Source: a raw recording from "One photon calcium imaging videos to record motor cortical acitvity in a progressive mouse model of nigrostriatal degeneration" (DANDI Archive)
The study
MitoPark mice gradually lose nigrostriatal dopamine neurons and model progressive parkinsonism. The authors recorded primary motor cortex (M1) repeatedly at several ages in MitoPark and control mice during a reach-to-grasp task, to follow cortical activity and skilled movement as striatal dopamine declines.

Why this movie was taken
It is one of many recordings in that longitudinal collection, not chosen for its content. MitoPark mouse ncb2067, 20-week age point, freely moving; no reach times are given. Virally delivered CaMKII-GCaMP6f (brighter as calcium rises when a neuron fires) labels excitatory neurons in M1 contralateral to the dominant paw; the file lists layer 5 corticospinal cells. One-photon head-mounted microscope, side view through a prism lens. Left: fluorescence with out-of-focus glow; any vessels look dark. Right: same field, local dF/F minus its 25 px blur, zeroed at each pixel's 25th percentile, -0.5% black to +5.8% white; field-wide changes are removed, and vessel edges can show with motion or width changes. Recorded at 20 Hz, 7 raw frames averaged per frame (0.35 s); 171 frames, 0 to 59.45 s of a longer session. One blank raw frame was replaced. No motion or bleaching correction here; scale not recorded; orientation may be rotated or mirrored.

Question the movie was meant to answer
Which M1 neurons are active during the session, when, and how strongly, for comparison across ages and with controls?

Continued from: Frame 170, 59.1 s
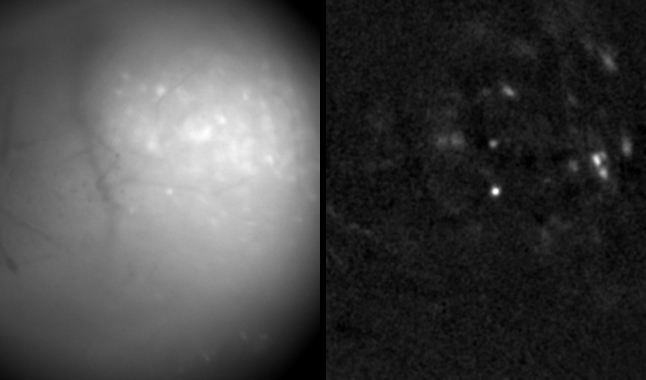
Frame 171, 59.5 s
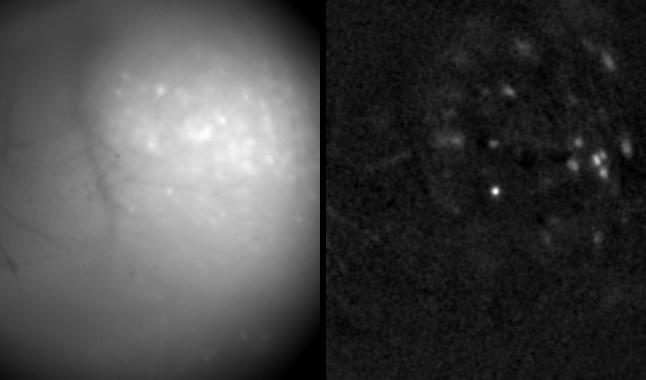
New neurons on the field-edge side are being recruited as the movie ends. A soma invisible at 59.1 s is clearly raised one frame later, and the weakly active cell below it strengthens. A small cell far below also appears. GCaMP6f rises quickly once spiking starts, so a one-frame onset fits fresh firing, and the sharp, unshifted lower soma argues against displacement. Meanwhile the upper soma of the edge pair is falling, so its calcium is probably being cleared. The third spot beside it persists as the pair dims, supporting a separate neighbour.

The small lower soma is still close to display saturation without a visible process, so its somatic calcium has outlasted the probable dendritic signal. The soma between it and the elongated upper cell fades, as does that upper cell. A vessel-edge streak returns, so the brighter diffuse upper patch is uncertain. Activity thus ends as it ran, in staggered turns, with no behavioural event to assign it to.

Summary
Excitatory neurons of primary motor cortex integrate cortical and thalamic input and send commands to brainstem and spinal cord. GCaMP6f reports the calcium that enters when they fire. Over this minute, activity stayed sparse and passed between single cells and small groups, while most labelled cells stayed near their own baselines. Two neighbouring somata dominated at 0 s and cleared by 5.6 s; another fired one strong burst that peaked near 7.3 s. A neuron beside the central cluster then held the display saturated from about 10.1-10.8 s until 25.2 s, through bursts near 12.6, 15.0, 17.1, 19.6 and 22.0 s, with a weaker one at 27.3 s, nearing baseline only around 32 s. Small groups joined within about 0.7 s near 16.4 s and 25.2-25.9 s, which could be shared input, but onsets over the whole minute cluster no more than chance predicts. Later a second tapered edge cell peaked (35.7 s), a knot of cells followed (about 40 s), and one neuron burst twice with its probable apical dendrite (peaks 43.0 and 49.0 s). An upper pair (52.8 s) and a small lower soma (56.3 and 58.4 s) followed, and new cells were still joining at 59.5 s.

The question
Partly. The movie shows which neurons rose and roughly when: the pair at 0 s, the neuron beside the cluster at 15.0 s, several scattered cells at 27.3 s, the neuron with a loaded dendrite at 48.3 s, and the small lower soma with field-edge cells at 59.5 s. Strength is known only in part. The dF/F display saturates; the raw fluorescence extends the range, to about 10-11% for the strongest peaks, but itself clips for several of the brightest cells. Each pixel is compared with its own baseline, field-wide changes are removed and defocused cells overlap. Steadily firing cells could be missed, and spike counts cannot be read. Without reach times, activity cannot be linked to movement. One animal at one age cannot show an effect of dopamine loss.

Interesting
1. One neuron stayed saturated for about 15 s by bursting again every 2-2.5 s, faster than its calcium could clear. The bursts recur clearly; whether they are paced by the cell, by rhythmic input or by repeated movement is unknown. One-minute clips from two control mice of the same age had longest events of about 8-9 s, and this mouse at 14 weeks about 12 s, against nearly 20 s here, but one cell in one clip cannot show an abnormality. Compare event durations and burst intervals in unsaturated data from whole sessions, aligned to behaviour video.

2. Probable apical dendrites lost signal before their somata. For the neuron at 43.0 and 49.0 s the dendrite halved in about 0.7 and 1.05 s and the soma in 1.4 and 2.45 s, after peaking together. Scaled to its own peak the dendrite still clears faster, which favours faster dendritic extrusion or stronger buffering at the soma over mere faintness. Somatic time constants were mostly 2.3-4 s, slow for GCaMP6f (viral half-decay about 0.35 s in visual cortex, PMC4177405), so a long somatic signal need not mean continued spiking. Two-photon imaging of traced dendrites would test this.

3. Close neighbours often seemed to fire in turn (54.9-58.8 s), yet across the movie a neighbour followed within 1.4 s no more often than with shuffled timing. Cells also rejoined in different combinations: the sharp soma joined the first burst near 43 s but not the second, and one of the upper pair fired again alone near 58.8 s. Flexible ensembles and independent firing both fit; confidence in any ordered handover is low. Whole-session, demixed traces aligned to reaches would have the power to decide.

